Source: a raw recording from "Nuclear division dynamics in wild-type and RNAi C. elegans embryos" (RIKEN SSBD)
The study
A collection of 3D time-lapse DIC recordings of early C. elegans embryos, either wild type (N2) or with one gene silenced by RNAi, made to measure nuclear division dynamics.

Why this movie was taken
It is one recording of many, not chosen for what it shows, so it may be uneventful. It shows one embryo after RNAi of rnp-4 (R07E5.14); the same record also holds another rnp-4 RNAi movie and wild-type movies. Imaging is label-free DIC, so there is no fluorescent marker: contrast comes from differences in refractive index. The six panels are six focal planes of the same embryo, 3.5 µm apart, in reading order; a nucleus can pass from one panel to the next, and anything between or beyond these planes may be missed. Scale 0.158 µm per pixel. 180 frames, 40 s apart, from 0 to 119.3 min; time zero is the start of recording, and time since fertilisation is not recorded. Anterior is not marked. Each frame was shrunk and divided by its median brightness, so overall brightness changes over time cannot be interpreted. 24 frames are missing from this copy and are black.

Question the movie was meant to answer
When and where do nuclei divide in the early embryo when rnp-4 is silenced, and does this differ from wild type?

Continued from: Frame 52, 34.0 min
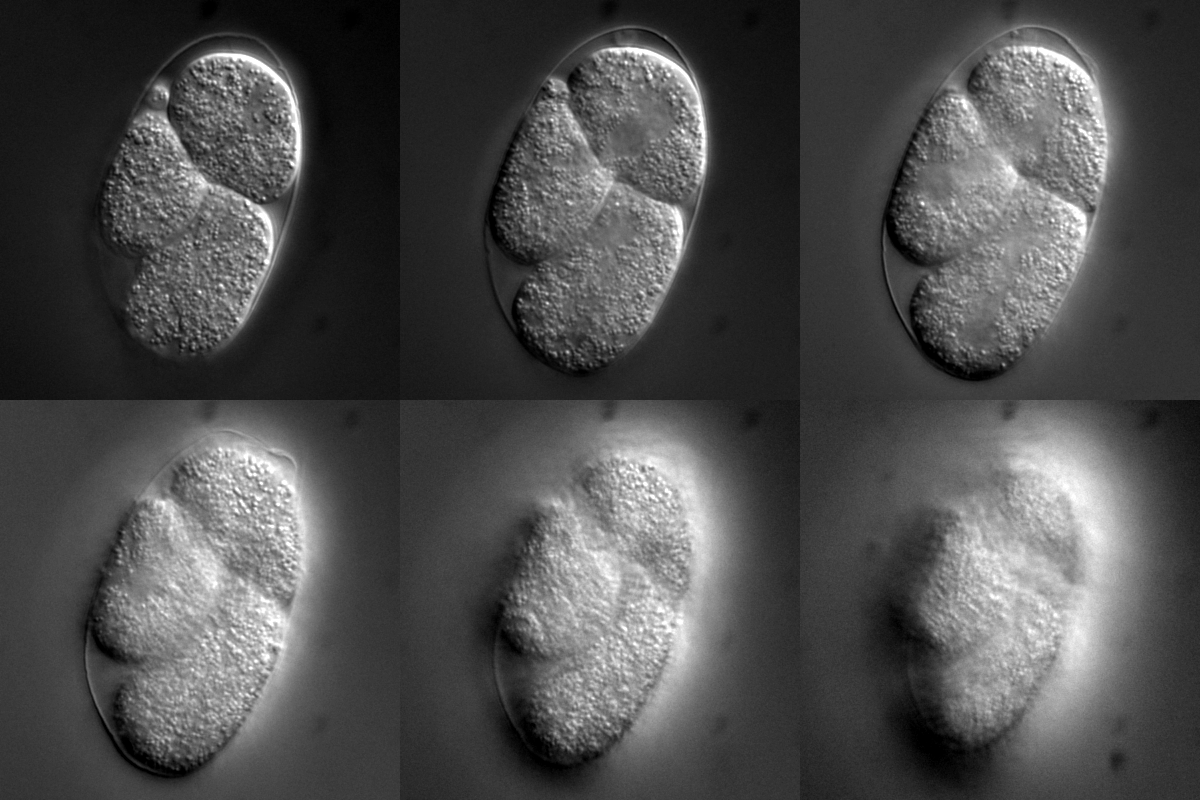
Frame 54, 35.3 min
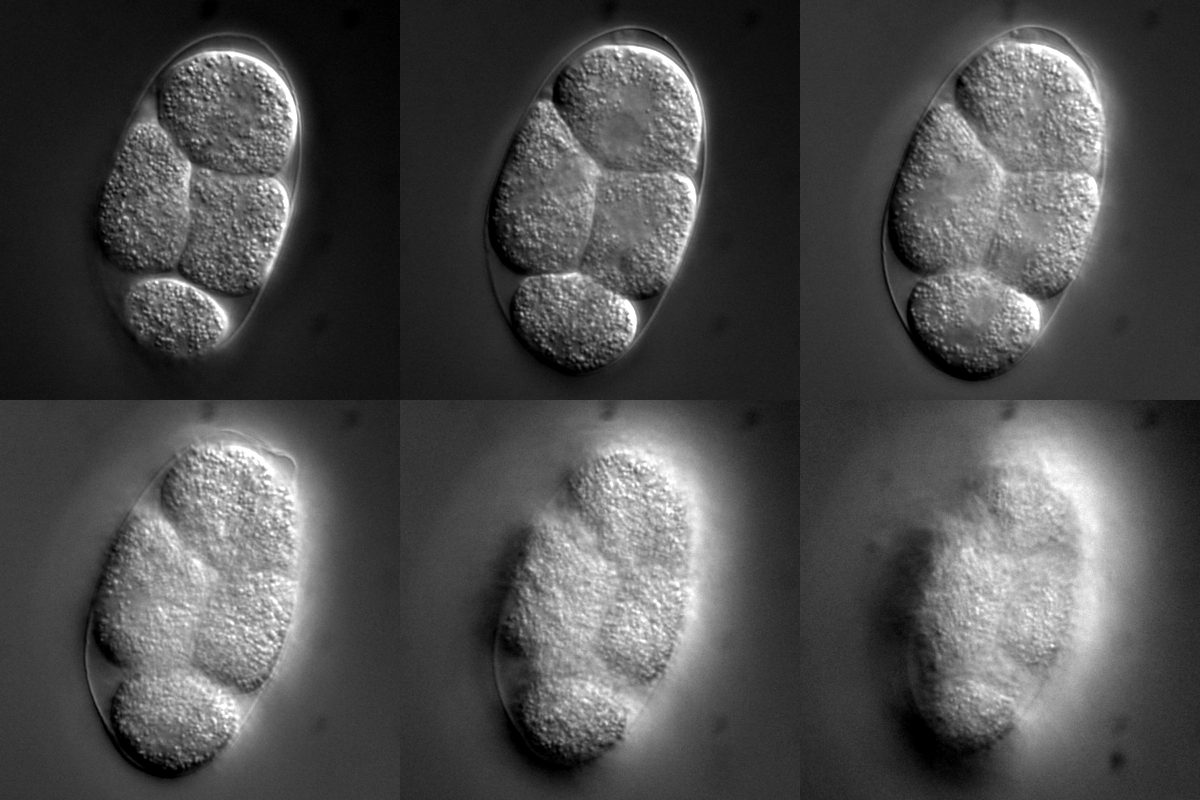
P1 has divided into EMS and P2, bringing the embryo to four cells. Its furrow first appeared at 34.7 min, deeper on the ABp side and only slight opposite. By 35.3 min a boundary separated the daughters in the clearer planes, although complete abscission cannot be resolved. Furrow onset came roughly 2–3 min after AB's was first noted, a lag broadly like wild type.

The furrow cut between the separated spindle poles and left P2 smaller than EMS, so posterior spindle displacement and size asymmetry appear to work again after rnp-4 RNAi.

ABa now holds a rounder smooth disc, visible from 34.7 min and probably its re-forming nucleus. The clear regions in the other cells remain diffuse.

EMS has squared up against ABa, while ABp reaches back to P2, giving the expected rhomboid. In wild type, the P2–ABp and P2–EMS contacts carry Notch and Wnt signals respectively; fate signalling itself is not visible here.

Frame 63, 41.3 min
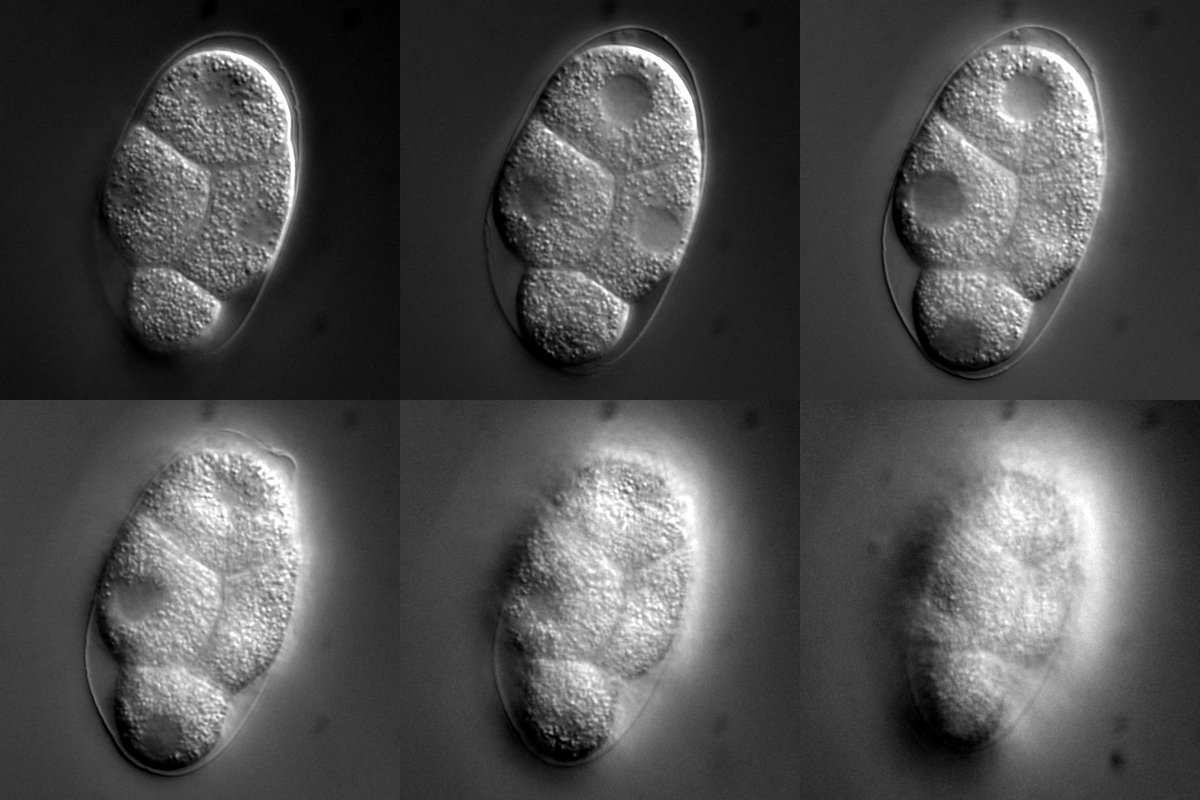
All four cells are now in interphase, with distinct nuclei that have rebuilt and are moving off-centre. Each was sharply outlined by 38.7 min; missing frames hide the order of reassembly. The ABa and ABp nuclei then enlarged modestly, probably by nuclear import. No nuclear outline has been lost, so the next mitoses have not visibly begun.

Compared with 35.3 min, ABa's nucleus has left its EMS-facing side for the anterior. ABp's settled near the dorsal cortex. EMS's shifted posteriorly at first, then about 5 µm ventrally between 38.7 and 41.3 min. P2's drifted gradually, about 5 µm from 36.7 to 41.3 min, from mid-cell towards the posterior cortex and its dorsal side. Dynein pulling on centrosomal microtubules probably moves them, though centrosomes are unresolved and passive flow could contribute.

ABa and ABp have flattened together, smoothing the notch between them, and P2 has narrowed against its neighbours. This probably reflects adhesion and cortical relaxation after cytokinesis. The four-cell arrangement persists, with no clear spatial defect after rnp-4 RNAi.

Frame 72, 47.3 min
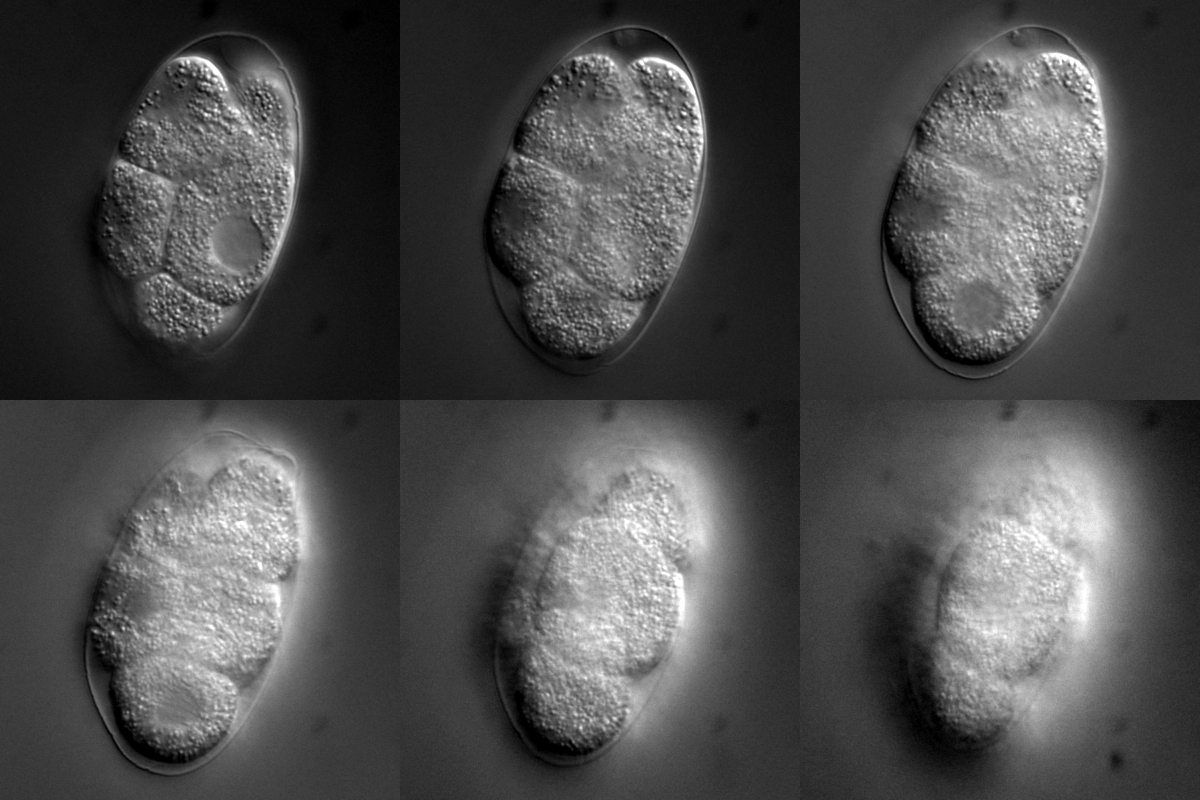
ABa is now in cytokinesis, and ABp is probably dividing with it, while EMS and P2 lag, so AB-lineage timing still leads after rnp-4 RNAi. ABa's clear region shrank and blurred by 45.3 min. An anterior dent at 46.7 min became a sharp furrow within 40 s, splitting ABa's tip across several planes.

ABp's nucleus, still outlined near the dorsal cortex at 43.3 min, had become irregular by 45.3. By 46.7–47.3 min a dorsal cell remained in the shallow planes while a large rounded body filled the deepest planes beneath EMS. ABp has therefore probably divided through depth and obliquely. In wild type, ABa and ABp divide left–right, and chiral cortical flows skew both divisions by about 20° [PMC7394549]; handedness cannot be established here.

EMS is still in interphase or prophase. Its nucleus stays large, round and sharply outlined, but moved about one plane shallower by 46.7 min, perhaps because the deep ABp daughter spread underneath and EMS shifted. P2's still-outlined nucleus moved about 5 µm from near its cortex to mid-cell between 45.3 and 46.7 min, as P1's did before mitosis, probably by dynein-driven centring.

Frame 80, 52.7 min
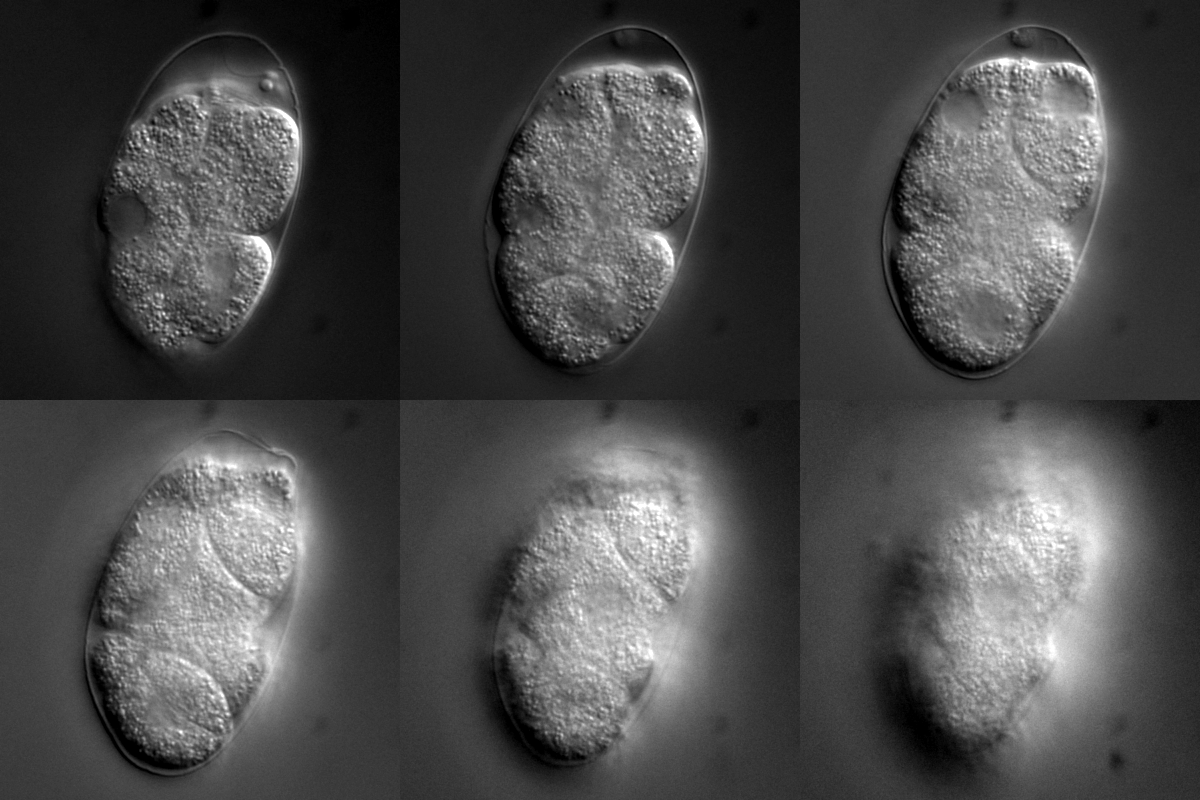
ABa and probably ABp have completed division, EMS is following, and P2 still lags. The ABa furrow deepened by 48.0 min, and a boundary separated its daughters by 50.0. By 52.0 min each held a smooth disc, probably a re-formed nucleus, and their bulging tips had flattened together, consistent with relaxation and adhesion. The ventral, EMS-side daughter also spread posteriorly, pushing back its notch with EMS. In wild type, chiral spindle skew and cortical flow shift ABa's daughters unequally; the same may happen here.

The shallow, dorsal ABp daughter shows a re-forming nucleus from about 49.3 min, sharply outlined by 52.7. A faint clear region deep in mid-embryo probably belongs to its sister.

EMS's shallow nucleus was round until 48.7 min, lengthened along the anterior–posterior axis by 50.0 and was diffuse by 51.3, suggesting envelope breakdown and an axial spindle. A furrow then cut in from the ventral surface by 52.0 min, leaving a clear region in the half beside P2, probably future E. In wild type, P2 signals orient this spindle and make the daughter touching P2 endodermal [PMC11030239]; the orientation here fits. P2 keeps a clear disc, less sharp by 52.7 min, without a convincing furrow. This order resembles wild type.

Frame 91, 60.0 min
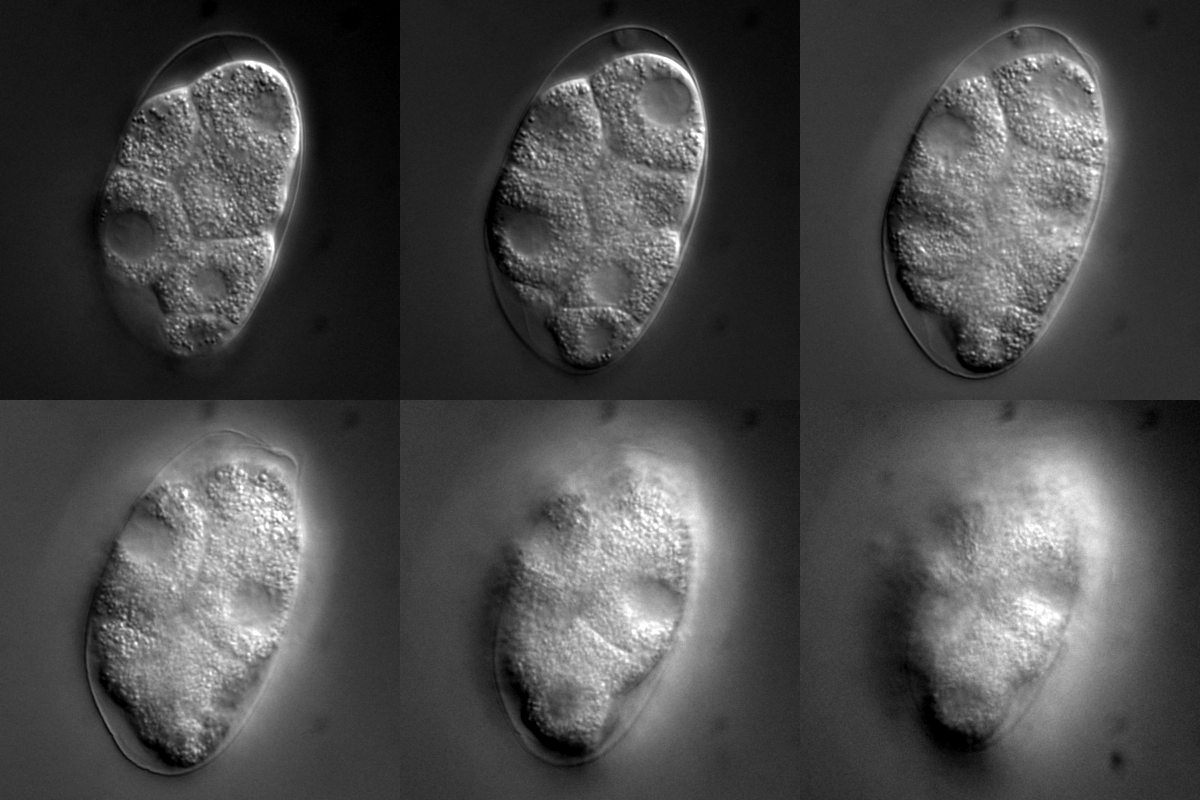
The embryo has probably reached the eight-cell stage, P2 dividing last into larger C and smaller P3. P2's nuclear outline was largely lost by 54.0 min. After missing frames, by 56.7 min a small bounded cell with its own smooth disc occupied the posterior tip, while a larger rounded cell lay several planes deeper. Its disc became clear only by 60.0 min. The depth offset suggests a tilted spindle, and the size difference suggests germline asymmetry persists after rnp-4 RNAi.

At least seven nuclei are now distinguishable. ABp's shallow daughter keeps a sharp nucleus at the dorsal cortex; its deep sister's nucleus rose from mid-embryo to the ventral flank by 57.3 min. E's rounded nucleus sits in front of P3. Between E and ABa's daughters lies a cell with a clear boundary, probably MS, its nucleus not yet resolved.

ABa's daughters slid past each other: the ventral one moved anteriorly and shallower, reversing its earlier posterior spread, while its dorsal sister's nucleus settled posteriorly and deeper. Cortical contractility and contacts between rounding neighbours probably drive this rearrangement; it may contribute to chiral skew, but handedness is unresolved. Neither nucleus shows clear mitotic entry.

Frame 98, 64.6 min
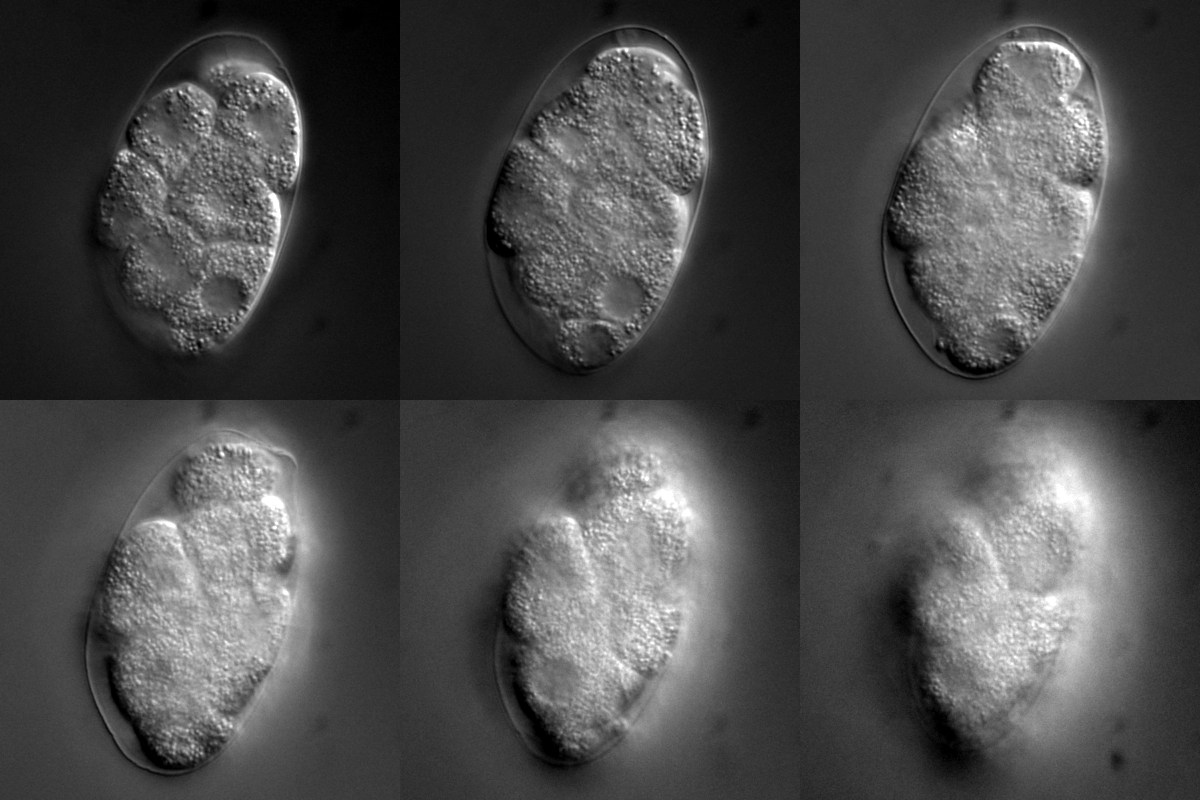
The AB lineage is entering another nearly synchronous round of division, the step that takes a wild-type embryo from eight cells to twelve. Both ABa daughters kept outlined nuclei until 61.3 min, but these had blurred by 62.6 and were gone by 64.0. The nuclei of ABp's two daughters, one shallow at the dorsal cortex and one deep on the ventral flank, faded over the same period, so all four AB cells are in step.

Anterior cells then changed shape quickly. A boundary set off a rounded tip cell in the deeper planes by 63.3 min, and shallow and lateral notches deepened by 64.0–64.6. Some are probably cleavage furrows; others may be clefts opening as mitotic cells round up and tense their cortex. Daughters cannot be counted reliably.

P3, E beside it and the deep, probable C cell retain discs. MS, wedged between ABa's descendants and E, stays undivided with no sharp nucleus in these planes. Lineage-specific timing therefore persists after rnp-4 RNAi. In wild type, unequal inheritance of cell-cycle regulators and cell size helps set these differences.

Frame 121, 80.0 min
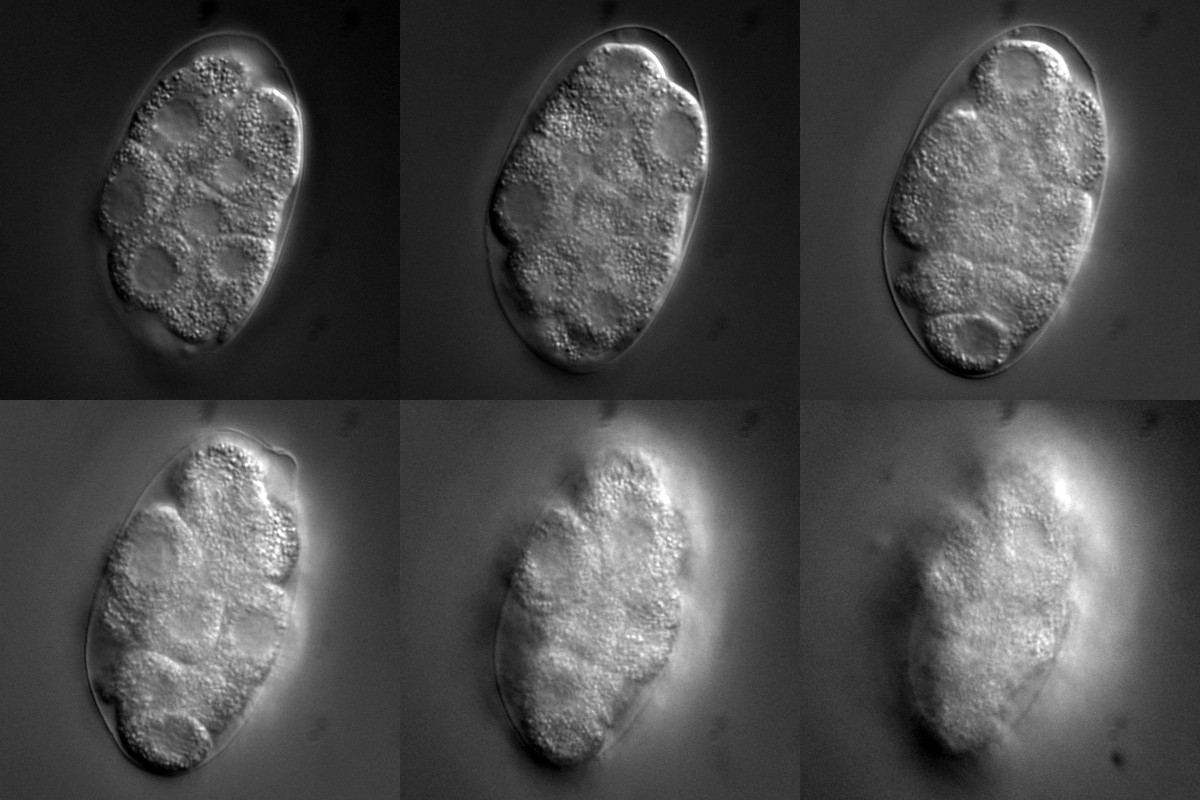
The AB lineage has finished its round and is back in interphase, and MS, E and C have divided after it, bringing the embryo to about fifteen cells. Smooth nuclei had re-formed in several anterior and lateral cells by 68.0 min, so most clefts noted earlier probably became true boundaries. Those nuclei then enlarged, probably by import, and at least a dozen are distinguishable by 80.0 min.

MS divided first. Its large nucleus stood out between the anterior cells and E by 66.6 min, blurred from 68.6, and had been replaced by two clear regions at 71.3; a boundary separated an anterior from a posterior daughter by 72.6. E followed within a minute or two: its outline was still sharp at 69.3 min and gone by 72.0, and a ventral notch appeared at its posterior end at 72.6. By 74.6 the front daughter, probably Ea, had its own nucleus; the rear one, probably Ep, was visible a plane deeper by 80.0.

The deep, probable C cell kept its nucleus at 72.0 min but not at 74.6. A sharp boundary crossed its region by 77.3, and faint nuclei lay either side by 80.0, so it too probably divided.

P3 remains undivided, its nucleus larger and sharply outlined. This AB-first, germline-last order resembles wild type.

